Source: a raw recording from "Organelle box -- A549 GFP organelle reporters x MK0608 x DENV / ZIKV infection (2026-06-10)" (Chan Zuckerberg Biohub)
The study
Live A549 human lung adenocarcinoma cells carry one GFP organelle marker and one mCherry virus reporter. Wells combine dengue, Zika or no infection with the viral replication inhibitor MK-0608 or its solvent DMSO.

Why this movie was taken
It is one of many fields in the collection, not chosen for what it shows. This field is from well C1: dengue virus with DMSO (vehicle), no antiviral. Top left: GFP-SEC61B, endoplasmic reticulum (maximum projection, perhaps not the cells' whole depth). Top right: label-free phase, one plane. Bottom left: mCherry pAL40, dengue infection sensor. Bottom right: merge, GFP green, mCherry magenta. From general knowledge, not the record, such sensors are anchored in the endoplasmic reticulum and can enter the nucleus once cut by the viral protease. Spinning-disk confocal, 0.352 µm per pixel. Four frames, at 0, 6, 12 and 18 h after the first; filming began a few hours after virus was added (exact delay and dose not given). Cells may move, divide or detach unseen between frames. Fluorescence is reduced in size, gamma 0.7, fixed contrast; bright parts can saturate. Bleaching, drift and focus are uncorrected.

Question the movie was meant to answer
Do the distributions of the sensor and the endoplasmic reticulum marker, or the cells' appearance, change over 18 h, and in which cells?

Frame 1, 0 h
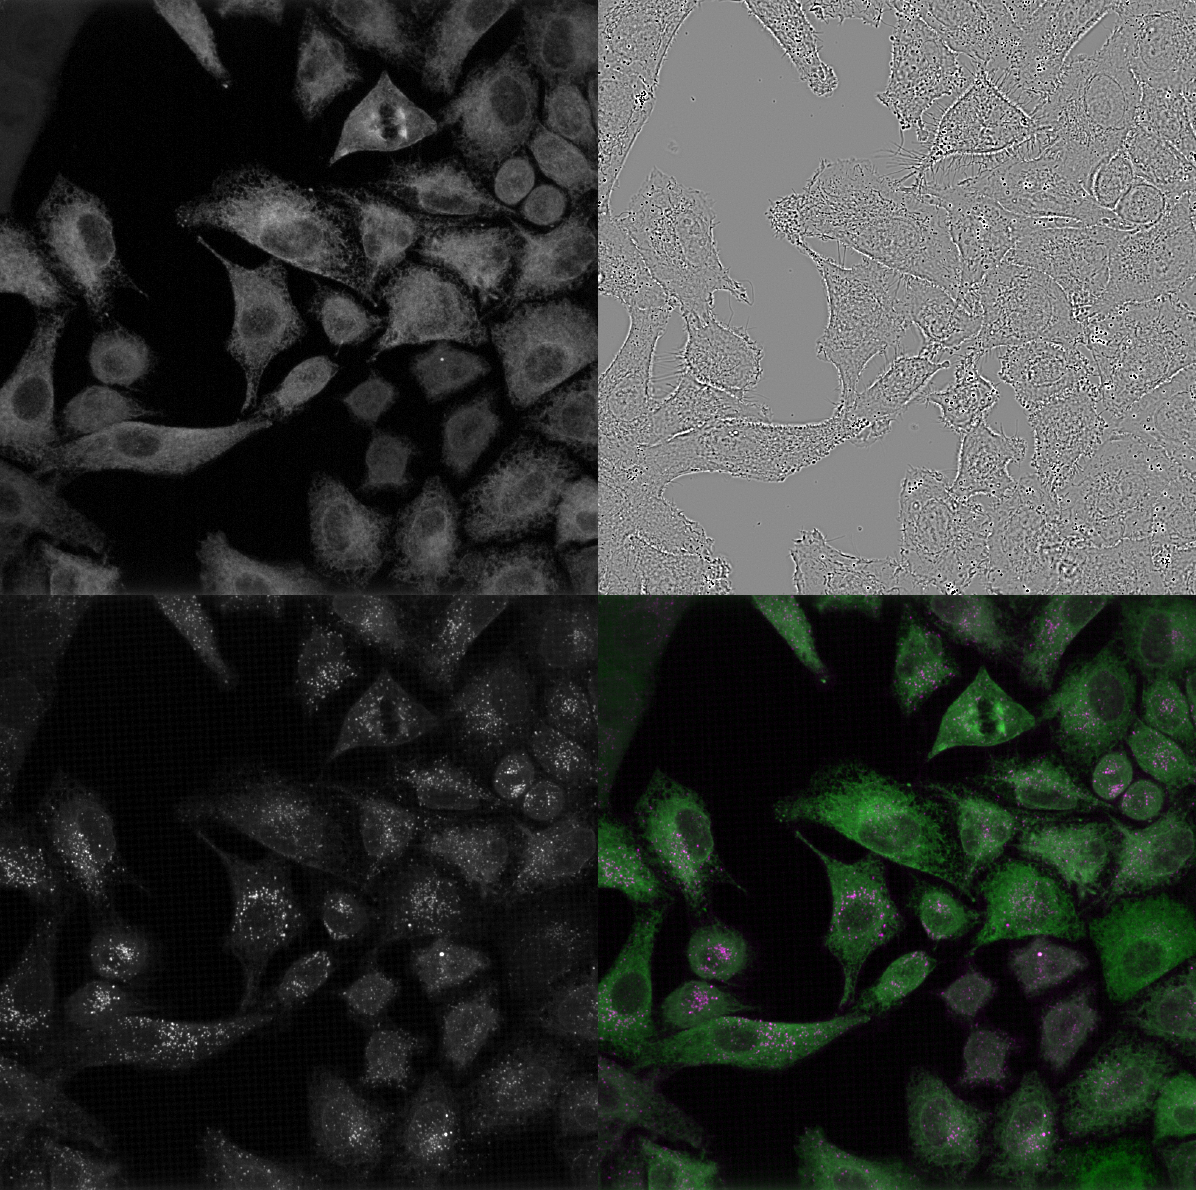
These A549 lung carcinoma cells carry two readouts of one organelle. SEC61B, part of the translocon that feeds new proteins into the endoplasmic reticulum (ER), marks that membrane network. Dengue translates its polyprotein there, and in other work remodels the membrane into replication compartments. The sensor is probably tethered to the same membrane until the viral NS2B-3 protease cuts it, freeing mCherry to enter the nucleus. With only DMSO present, replication is not drug-blocked, so the movie tests whether and where that switch occurs.

At this point the population looks largely healthy, with no clear sign of sensor activation. The ER forms a dense perinuclear mesh that thins into a lacy periphery, and most nuclei show as dimmer ovals. One cell is in mitosis, around metaphase or early anaphase, its ER excluded from a dark central band; two small, rounded neighbours nearby may be recent daughters. The sensor gives a weak diffuse signal plus perinuclear puncta, which could be mCherry surviving in lysosomes. Since puncta occur in most cells, they are poor evidence of infection. A small cluster of compact cells has little SEC61B relative to sensor, more likely uneven transgene expression than viral damage. Spread cells hold lamellae and retraction fibres, without widespread blebbing or detachment.

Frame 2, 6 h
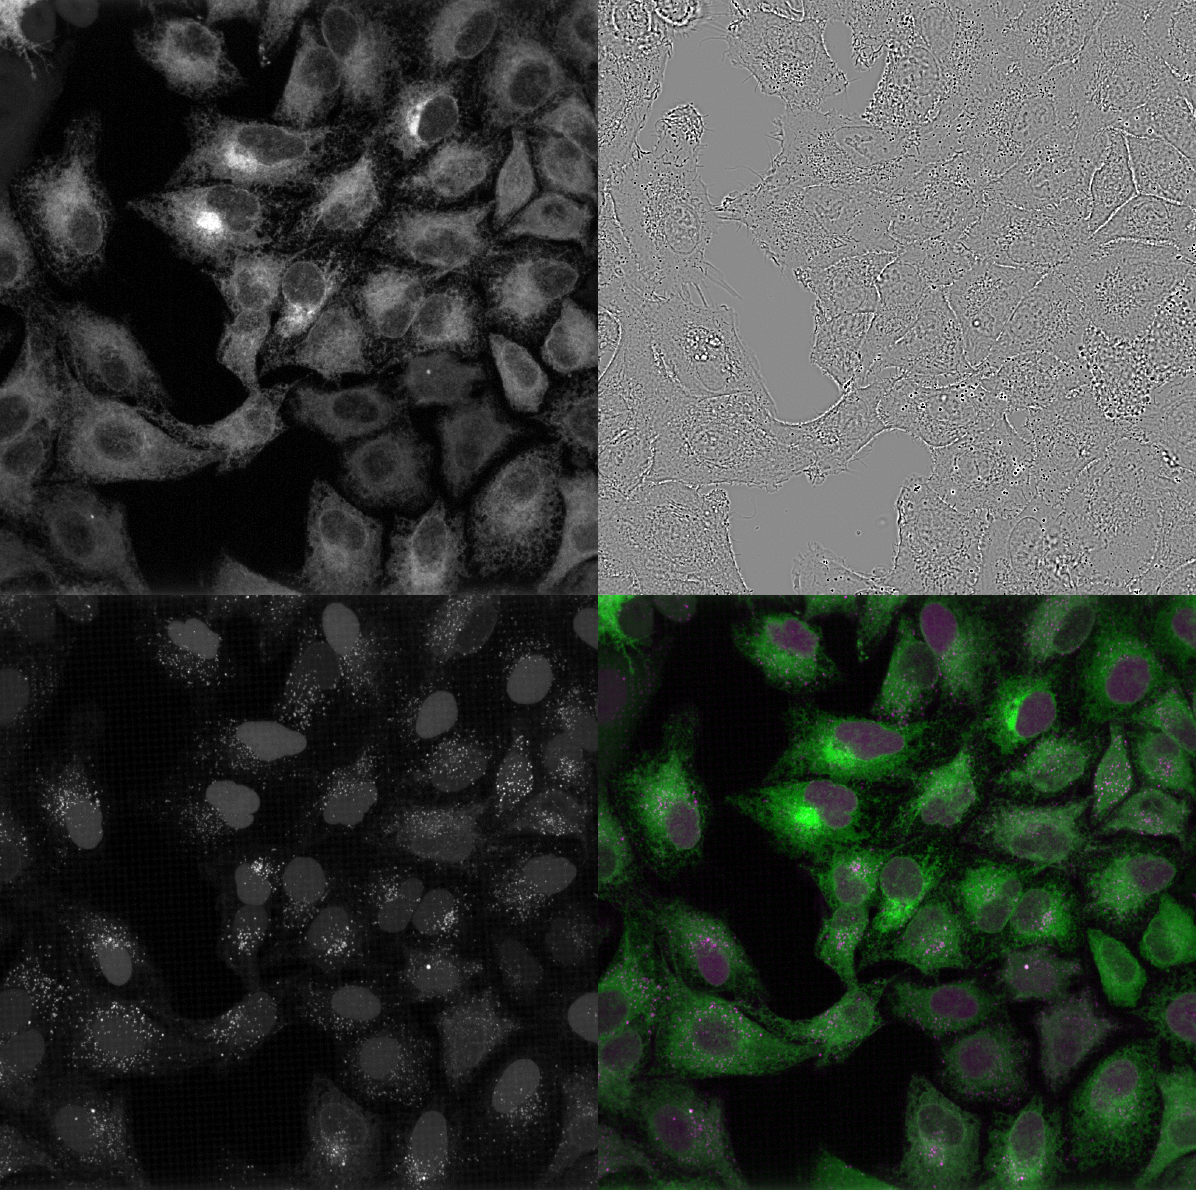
Dengue protease has probably become active in many of these cells: the sensor, absent from nuclei as a distinct fill at 0 h, now fills many of them evenly, as expected if NS2B-3 cuts mCherry free of the ER. The response is uneven. Some nuclei are strongly filled, others faintly, and several neighbours remain dark, which fits infections starting or progressing at different rates. Cytoplasmic puncta persist in cells with and without nuclear signal, supporting the view that they do not report infection.

The ER is reorganising in a subset. In at least four cells SEC61B concentrates in a dense patch beside the nucleus, and in one the nucleus is indented there. All four have nuclear sensor, but many sensor-positive cells keep an ordinary mesh, so membrane gathering probably follows protease activity. The patch may hold replication membranes, though SEC61B alone cannot show that. Two cells in the low-SEC61B area also have nuclear sensor. Most cells remain spread, so the switch precedes any widespread cell loss.

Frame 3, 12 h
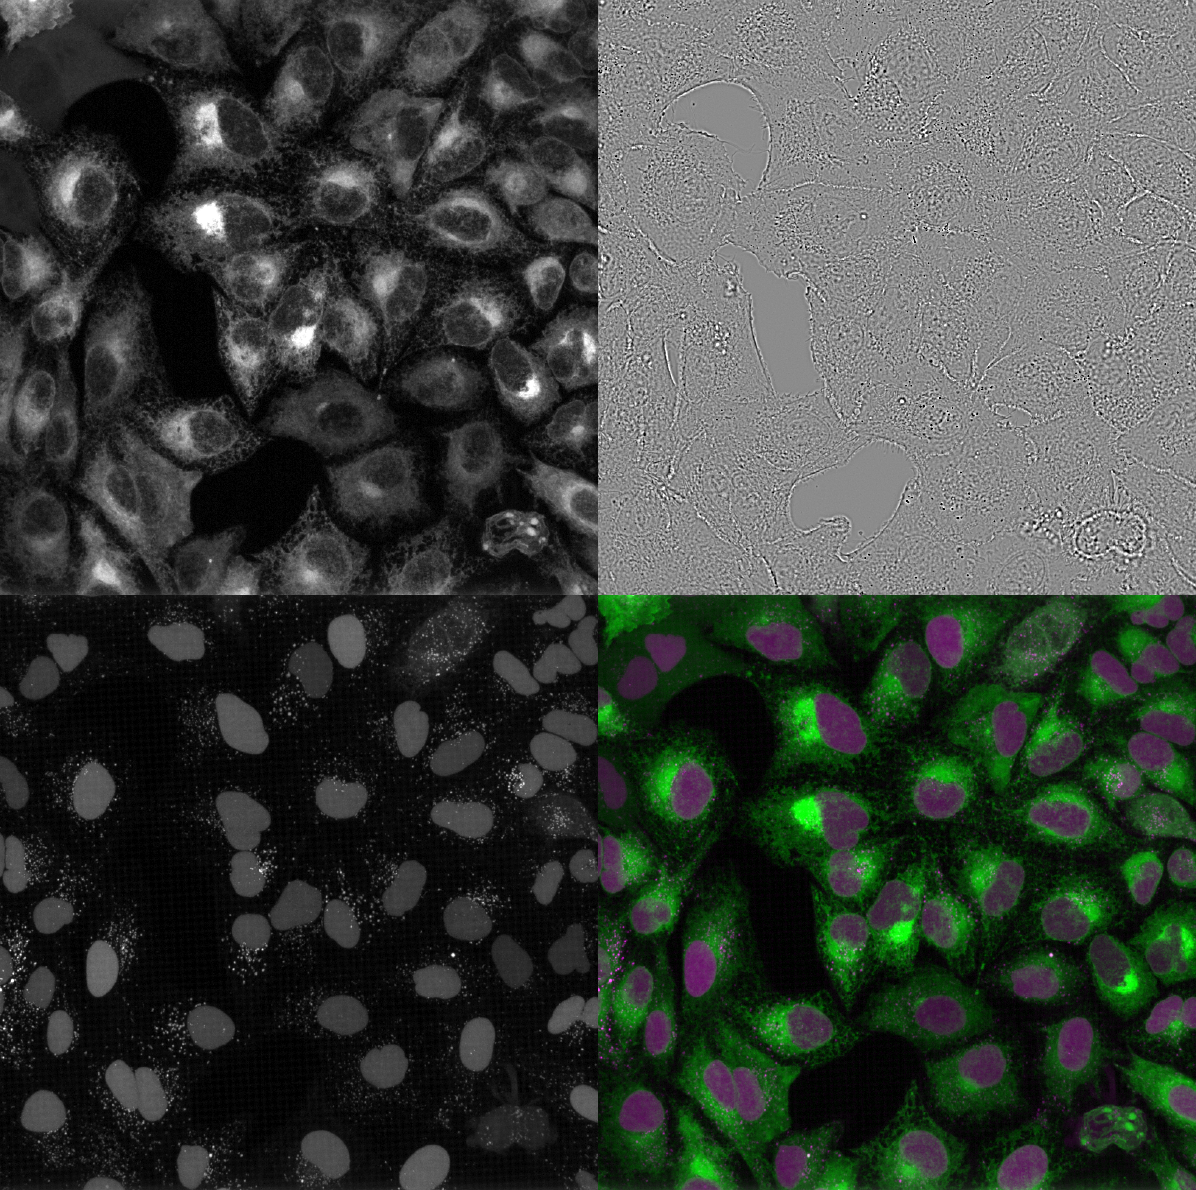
Protease activity has now probably spread to nearly the whole population: almost every nucleus is filled with sensor, including most that were dark or faint at 6 h. So many cells converting within 6 h fits staggered first-round infections better than slow spread between neighbours, and uninfected fields from the same experiment show no such filling over the same time. At least two cells lag: one near the upper edge and a small one at the right edge keep cytoplasmic puncta without nuclear fill, and neither has a dense ER patch. Puncta have dimmed in many converted cells while their nuclei brightened, whereas puncta in an uninfected field did not dim, so bleaching alone cannot explain the shift.

ER gathering follows in many more cells, as dense caps or crescents beside the nucleus. The brightest patches from 6 h persist in the same cells, so this is lasting reorganisation. Small patches in low-SEC61B cells argue against it requiring high marker expression.

Most cells remain spread and have narrowed the gaps. One cell has rounded up into two lobes with a furrow between them, sensor throughout its body and ER in bright sheets around clear zones. A spread cell with a sensor-filled nucleus lay there at 6 h, so this is probably a converted cell in cytokinesis, its nuclear mCherry released when the envelope broke down; abnormal division or early death remains possible.

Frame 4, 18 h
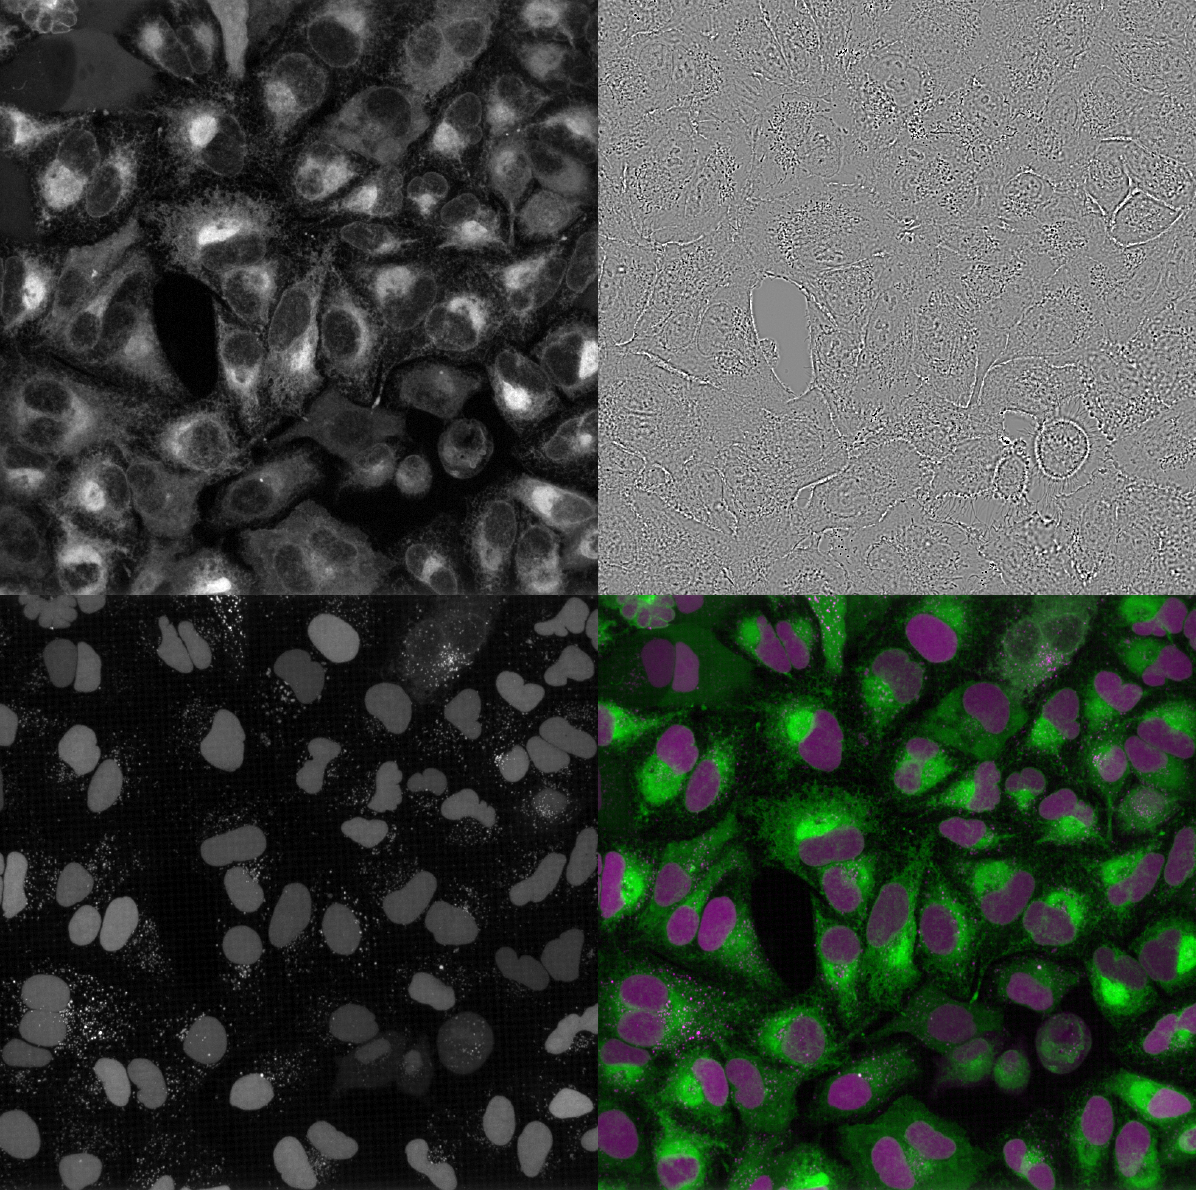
The proportion of cells with probable protease activity is near its ceiling: nearly every nucleus still holds sensor, and the small right-edge cell that lagged at 12 h has now filled its nucleus. Nuclear signal is still rising slightly, so cleavage or mCherry accumulation has not stopped. One upper-edge cell still keeps its sensor outside dark nuclei, with gathered puncta and no dense ER patch, so it is either uninfected or far behind.

ER gathering stays common but keeps changing shape. In one central cell the compact patch has loosened into a broader juxtanuclear mass, and in another it has become a bar along the nucleus. More nuclei are kidney-shaped or lobed, often with ER packed into the indentation. The membrane mass may press on them, although mitotic errors could also contribute and some lobed nuclei occur in uninfected fields. One corner cell has several small, sensor-filled nuclear compartments.

Converted cells probably keep dividing. Where the two-lobed cell lay at 12 h there are now two spread cells with filled nuclei, as expected of its daughters. Near the lower gap, one filled cell has apparently given way to two small neighbours with compact nuclei and sensor still in the cytoplasm, which fits recent daughters re-importing mCherry. Beside them a cell has rounded over retraction fibres with sensor spread through its body, fitting mitosis or, less likely, early death. Spread cells have closed two gaps and nearly surround a third. Widespread loss has not occurred by 18 h.

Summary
A549 cells carry SEC61B, which marks the endoplasmic reticulum (ER), and a dengue sensor that is probably tethered to the same membrane. Dengue makes its polyprotein there, and its NS2B-3 protease probably cuts the sensor, freeing mCherry to enter the nucleus, as in a similar published reporter (PMC9640912). At 0 h the sensor was weak, diffuse and punctate, without distinct nuclear filling, and the ER was a lacy mesh denser around the nucleus. By 6 h many nuclei had filled to different degrees, while only a few cells had a dense ER patch beside the nucleus. By 12 h nearly all nuclei were filled and ER gathering was common. At 18 h the converted share was near its ceiling, nuclear signal still rose slightly, ER masses had changed shape and more nuclei were indented or lobed. This order suggests that protease activity precedes visible membrane gathering, with cells starting at different times within a probable first round of infection. The patches resemble the perinuclear ER clusters that hold flavivirus replication compartments in other work (PMC10754076). Most cells stayed spread and closed much of the open space. Rounded cells at 12 and 18 h were probably dividing, since pairs of cells lie where single converted cells had been, so the switch did not prevent division. No death is certain.

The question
Yes, both distributions change. Sensor moves into nuclei in many cells between 0 and 6 h and in nearly all by 12 h; a right-edge cell follows by 18 h, and at least one upper-edge cell remains unconverted. SEC61B gathers beside the nucleus in at least four sensor-positive cells at 6 h and in many at 12 and 18 h, but not in every converted cell. Phase shows gap closure, local rounding and a two-lobed, probably dividing cell at 12 h, without widespread loss. The movie answers clearly what changes, but only partly in which cells, because six-hour gaps prevent secure tracking of most. Comparison fields support dengue as the cause: uninfected fields, with DMSO or MK-0608, show neither filled nuclei nor this widespread ER gathering over 18 h. In two dengue fields with MK-0608, filling came later, from about 12 h, and gathering was weaker at 18 h, so the drug appears to delay the switch there rather than abolish it. These are few fields from one well per condition.

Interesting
First, many nuclei at 18 h are kidney-shaped or lobed, often with ER in the indentation. The gathered membrane or the centrosome region may press on them; mitotic errors could explain the multi-compartment nuclei, and some lobed nuclei occur without virus. I am moderately confident of the association and unsure of the cause. Minute-scale imaging with lamin, centrosome and double-stranded RNA markers, compared with MK-0608, would test it.

Second, an upper-edge cell keeps dark nuclei at 12 and 18 h while its neighbours convert, and its puncta gather. It may have escaped infection, resist it, or carry a sensor that is not cut. The pattern is clear, but whether it is the same cell is only likely. Staining for NS3 and viral RNA after filming would separate these.

Third, puncta dim in many cells as nuclei fill. Their summed signal falls by about 40% over 18 h here but not in an uninfected DMSO field, so bleaching is not the main reason. Cutting may divert mCherry from lysosomes, or turnover may change. I am fairly confident of the dimming and much less of the cause. A lysosome marker and an uncleavable sensor would test this.

